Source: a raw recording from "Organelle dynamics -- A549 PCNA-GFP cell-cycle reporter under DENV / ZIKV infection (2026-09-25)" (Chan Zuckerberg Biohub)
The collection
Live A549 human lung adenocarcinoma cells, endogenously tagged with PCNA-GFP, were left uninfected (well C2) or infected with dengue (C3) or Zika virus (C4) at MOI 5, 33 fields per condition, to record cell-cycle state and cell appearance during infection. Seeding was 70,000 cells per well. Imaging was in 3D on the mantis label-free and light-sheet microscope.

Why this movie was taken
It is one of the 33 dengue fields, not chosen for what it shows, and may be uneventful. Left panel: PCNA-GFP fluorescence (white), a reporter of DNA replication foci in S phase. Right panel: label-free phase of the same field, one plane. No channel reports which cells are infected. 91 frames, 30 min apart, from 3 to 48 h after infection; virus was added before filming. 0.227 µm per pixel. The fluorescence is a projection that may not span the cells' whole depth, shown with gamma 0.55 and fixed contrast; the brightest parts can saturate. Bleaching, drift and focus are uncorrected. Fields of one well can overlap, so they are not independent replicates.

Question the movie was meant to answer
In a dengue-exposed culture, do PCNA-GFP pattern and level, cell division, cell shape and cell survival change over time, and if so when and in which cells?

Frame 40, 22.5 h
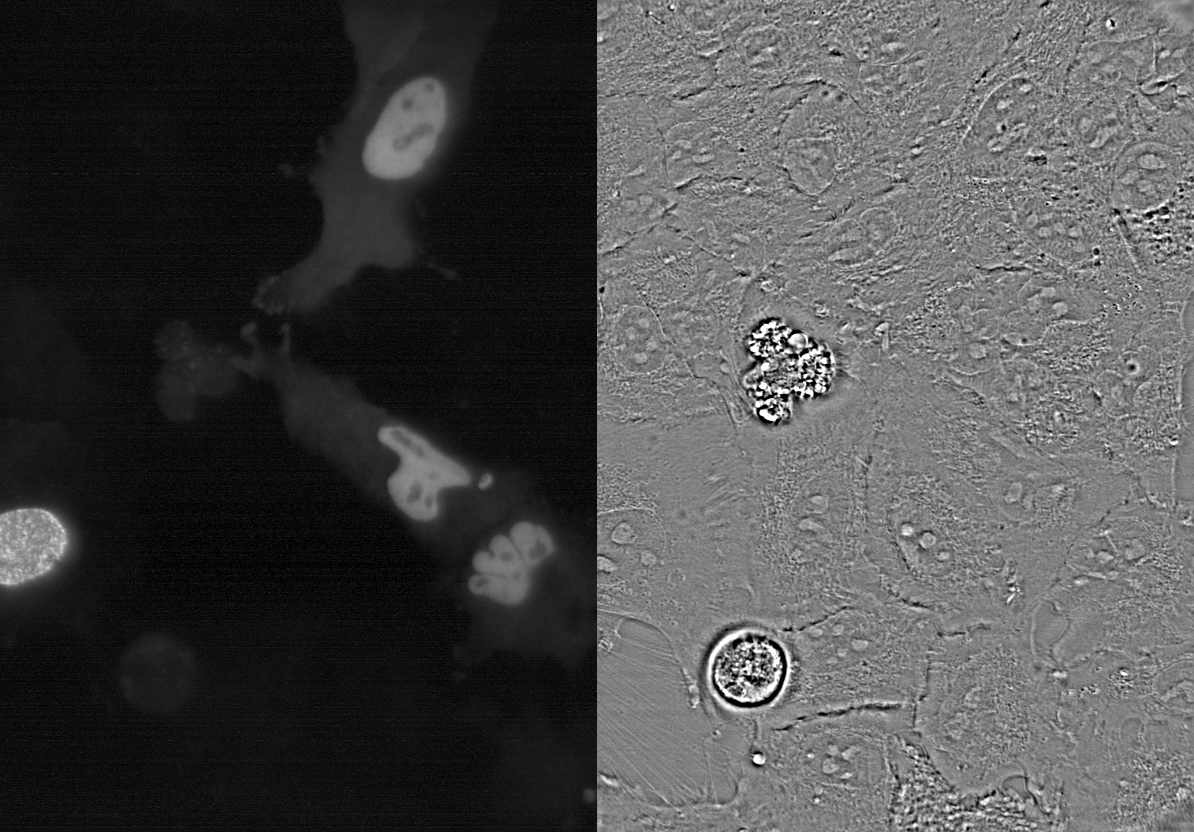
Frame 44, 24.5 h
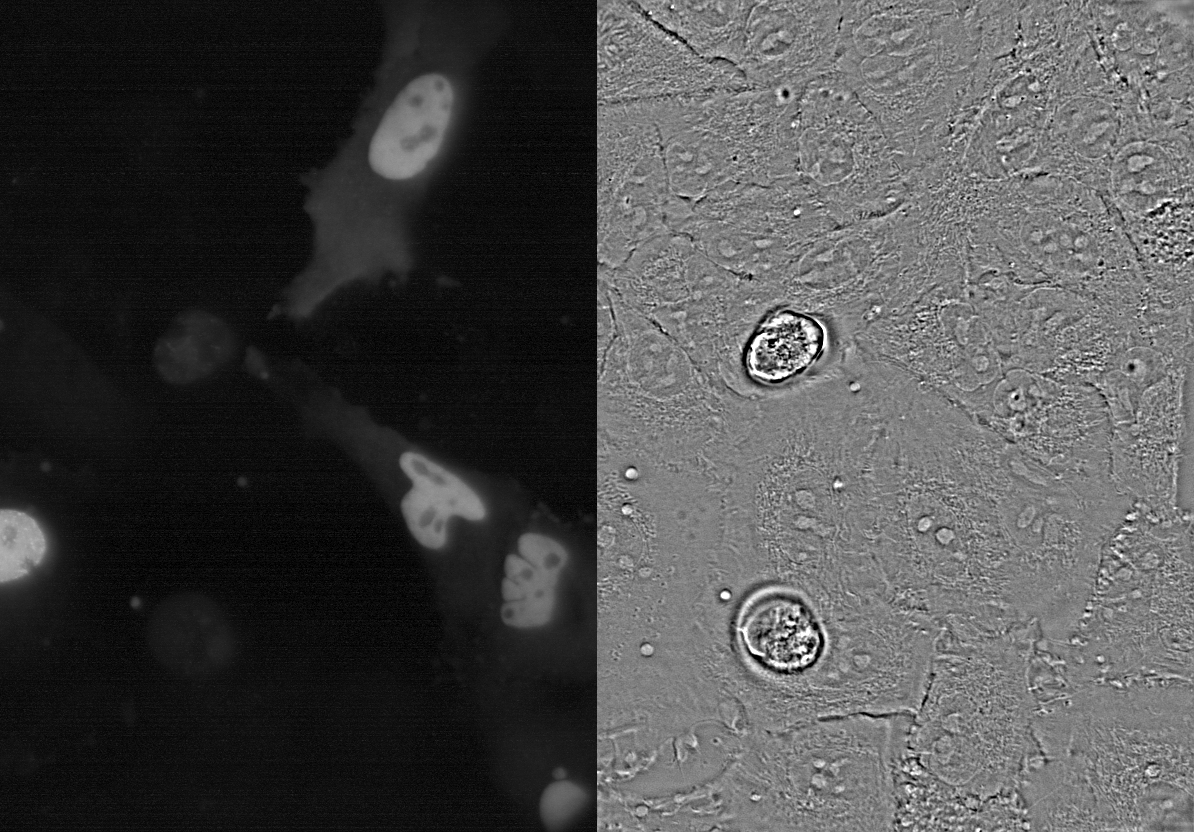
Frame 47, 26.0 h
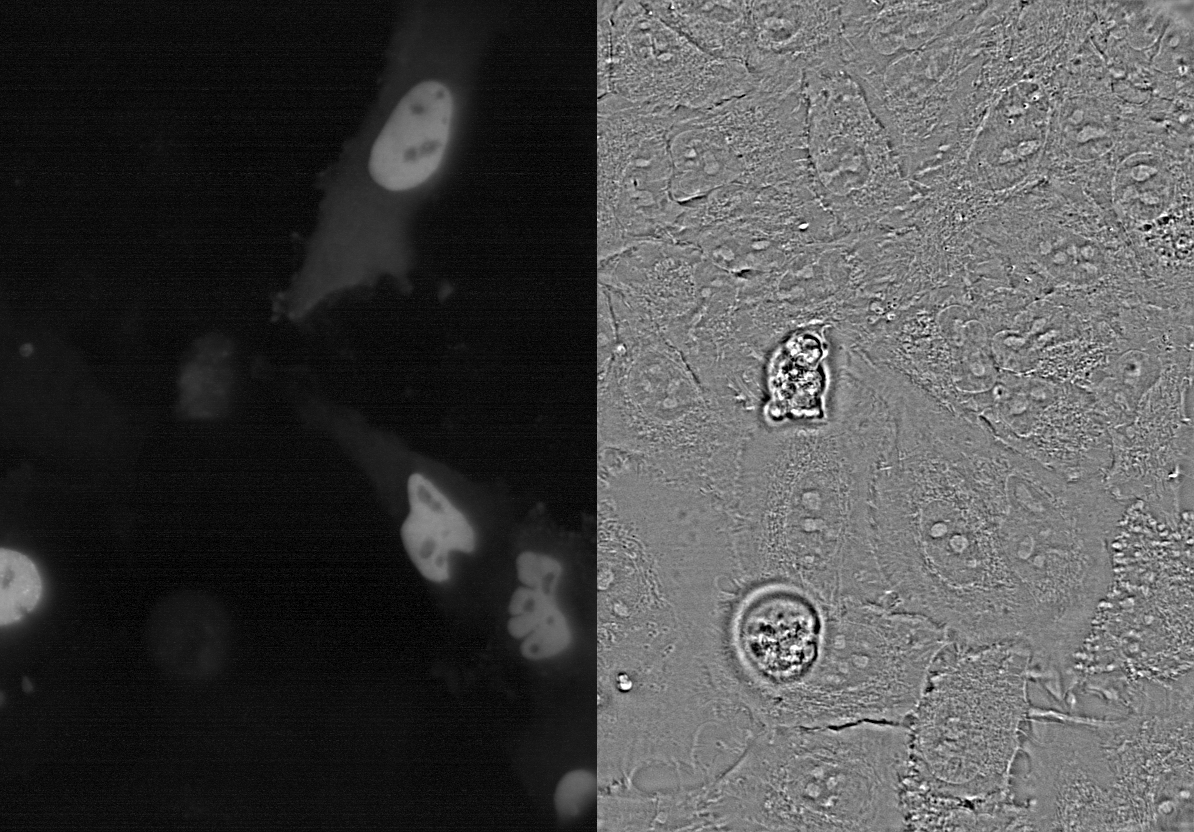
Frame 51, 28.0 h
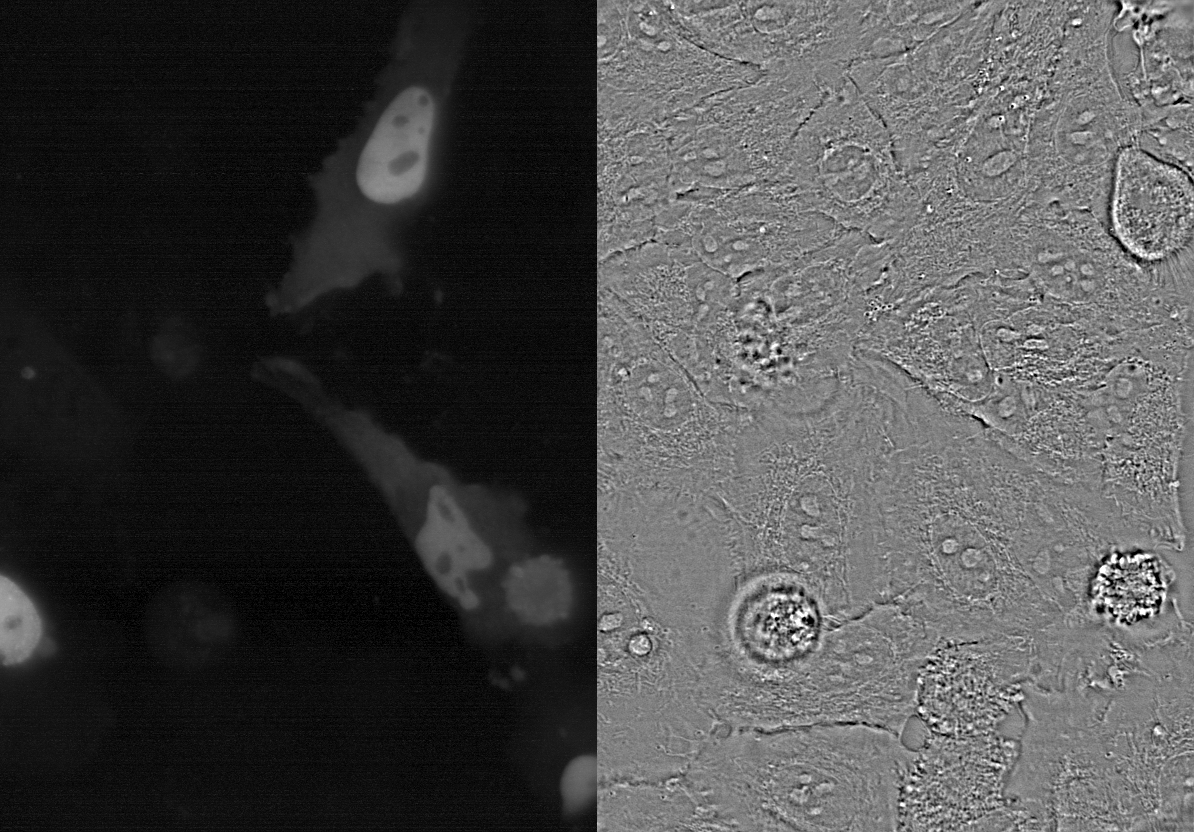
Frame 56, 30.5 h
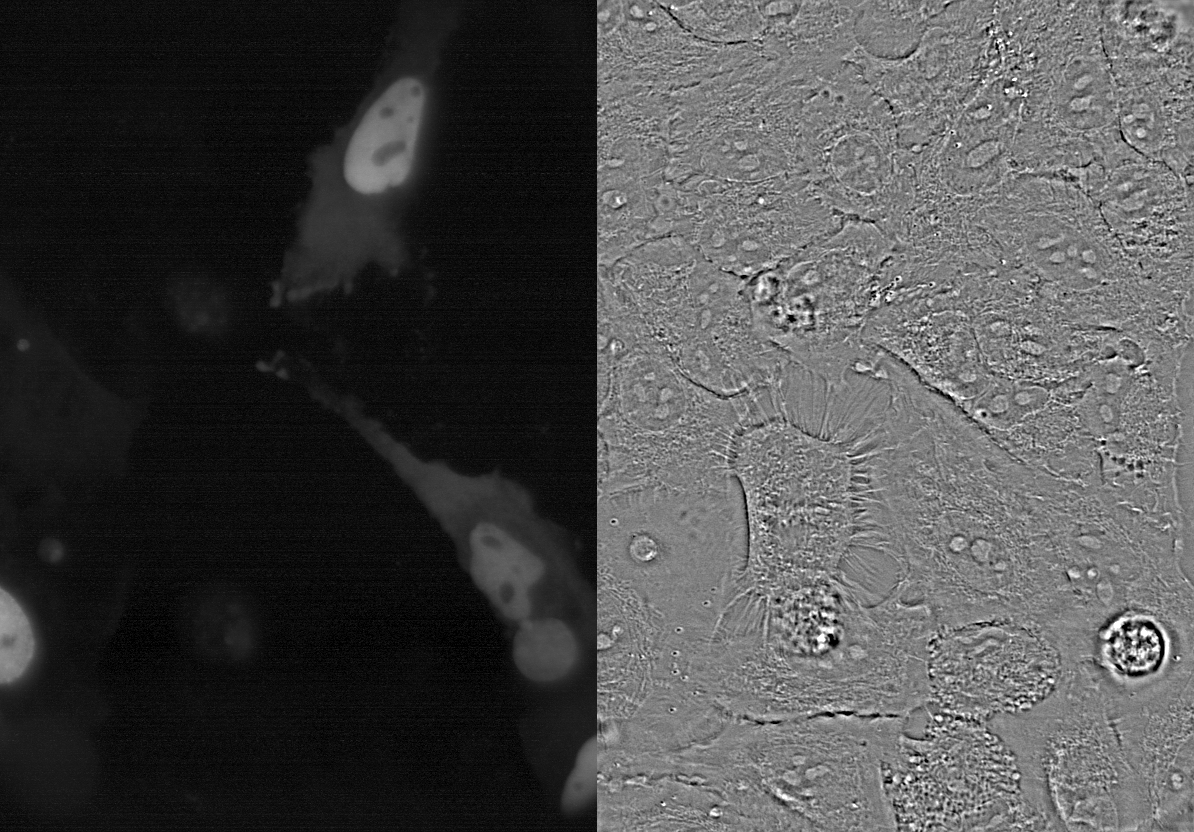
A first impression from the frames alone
Foci disappear at nearly the same clock time in different dengue-exposed cells, and no S-phase nucleus follows. Seen here: the last replicating nucleus loses its foci at 23-24 h and no PCNA-positive nucleus in view shows foci in the next 24 h. My earlier comparison recorded about four nuclei in a second dengue field losing foci at about 22.5-24 h, also without coarse foci, while replicating nuclei continued past 24 h in three uninfected fields. Cells at different points of S phase should not finish together, so shared clock time points to a culture-wide or infection-timed signal rather than ordinary completion. Inference: dengue replication, an interferon response or nucleotide depletion near one day could stop DNA synthesis. Neighbours without detectable PCNA-GFP still divide at 44-46 h, so either they had already replicated, they are uninfected, or the block is partial. Few reporters, one well per condition and possible field overlap limit this.

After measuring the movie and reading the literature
Dengue-exposed cells stop copying DNA before finishing
In one dengue-exposed well, 7 of 10 cells that stopped copying DNA after about 17.5 h did so without the usual late stage and were not seen to divide afterwards, but they did not stop at one shared time, and whether the virus caused this was not tested.

The first reader saw replication foci vanish at 23-24 h in the last replicating nucleus of this field, matched it to four nuclei in another, and inferred a shared, infection-timed signal. The event is real: foci appear at 12.5-13 h and go between frames 41 and 43, from a fine mid-S pattern. In 0336 four nuclei do so at 22.5-23.5 h.

The shared clock fails its test. The four nuclei are two sister pairs. In dengue field 0254 one nucleus starts S at 23-23.5 h and fades at 28-29 h, and another replicates to about 31 h; in 0128 one fades at 18 h. Unlabelled cells still divide at 40-45.5 h. 'No S phase follows' is also insecure: one 0336 nucleus turns punctate at 44-48 h.

A narrower result survives. With one fixed-disc measure, 7 of 10 dengue-field exits after about 17.5 h lack the late rise in granularity (peaks 0.118-0.151), against 0 of 6 earlier dengue exits and 0 of 7 measurable mock exits (0.172-0.330); an eighth mock exit was saturated. The three late dengue exits that do show it count against a general block. None of the seven was seen to divide. The main nucleus dies about 18 h later; in 0336 one dies and three remain at 48 h; mock nuclei usually divide within 1-9 h.

Limits are heavy. The gap to the lowest mock exit is small, two of the seven fade slowly with residue, S length overlaps mock, the seven are five lineages, and the measure was chosen after looking. Neighbours in the same image keep foci while others lose them, so focus, bleaching or display is an unlikely cause; a projection that misses part of a nucleus could hide some foci, but hardly all.

The best reading is premature, cell-by-cell end of DNA replication in those seven nuclei. Infection, DNA content and cause were not tested, and a well difference is a serious rival. The nearest paper opened, PMC5225315, shows dengue repressing host translation from 18 h in Huh7 and also in A549, a timing that fits, but the passages read do not concern replication. PMC9606669 gave nothing on S phase in the passages read. The record reports no result, and searches found no report of this in dengue-exposed cells. The next test is blind scoring of late foci at every exit in all fields, with an infection marker and replicate wells.

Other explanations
1. Culture-wide signal near 23 h (interferon, nucleotides). For: 5 losses in two fields within 22.5-24 h. Against: S entry at 23-23.5 h and S to 31 h in 0254, fading at 18 h in 0128, and unlabelled cells dividing at about 40-45.5 h in the main field. 10%.
2. Shared birth explains the shared time. For: 4 of the 5 are two sister pairs born 2 h apart, with ordinary S lengths. It does not explain the missing late stage. 70% as the main reason for the coincidence.
3. Ordinary completion, late stage missed by 30-min sampling or by the small measured gap. For: S length of five is within or near the mock range; lowest mock peak 0.172. Against: coarse foci last 2-3 h in mock; none of the seven divides. 15%.
4. Focus, bleaching, phototoxicity or the projection. Against: same-frame neighbours keep foci, nuclear edges and nucleoli stay sharp, brightness barely falls, mock is imaged alike. A thin projection could hide foci lying outside it, but all of them in seven nuclei is unlikely. 5-8%.
5. Well effect (density, medium, inoculum components) without viral replication. Not testable here. 30% as cause.
6. Few late S nuclei because many reporter cells die or rest; some mock nuclei also rest over 18 h. Likely contributes to the late absence.

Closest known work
PMC5225315 (opened at passages): dengue represses host translation, measurable at 18 h in Huh7, strong by 36 h, also in A549, and argued not to depend on interferon. Same virus and one same cell line; the passages read concern translation, not S phase or PCNA. This is the nearest paper opened and a possible mechanism only. PMC9606669 (opened at passages): Zika in A549 and RPE cells, DNA-PKcs restricts spread; cites Zika-induced DNA breaks in neural progenitors; my search words 'S phase', 'cell cycle', 'replication stress' and 'PCNA' gave no passage on replication. PMC9937006 (not opened): a coronavirus arrests cells in S through polymerase delta; same kind of effect, different virus. PMC7349641 (not opened): p21 can displace partners from PCNA. PMC9640912 (not opened): live dengue imaging with an ER reporter. Left as new: time-resolved loss of PCNA foci without the late stage in dengue-exposed cells, 7 of 10 exits, one well. Virus-induced S-phase arrest as a kind is known.

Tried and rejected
Shared clock: rejected by 0254, 0128 and the sister pairs. My own earlier wording that these cells never re-enter S: dropped, because a 0336 nucleus becomes punctate at 44-48 h. The 0128 upper-left edge nucleus, first called unclear, measured 0.220 and is now counted as having a late stage, against my reading. S length: does not separate the conditions, except two dengue nuclei at about 5.5 h. Automatic tracks alone: rejected for counts because of fragments, merged nuclei and dying cells. Mock 0045 C: not measurable, saturated. Earlier doubt about the main nucleus's identity: it was followed to death by its shape. Movies present on disk but not opened were not read.

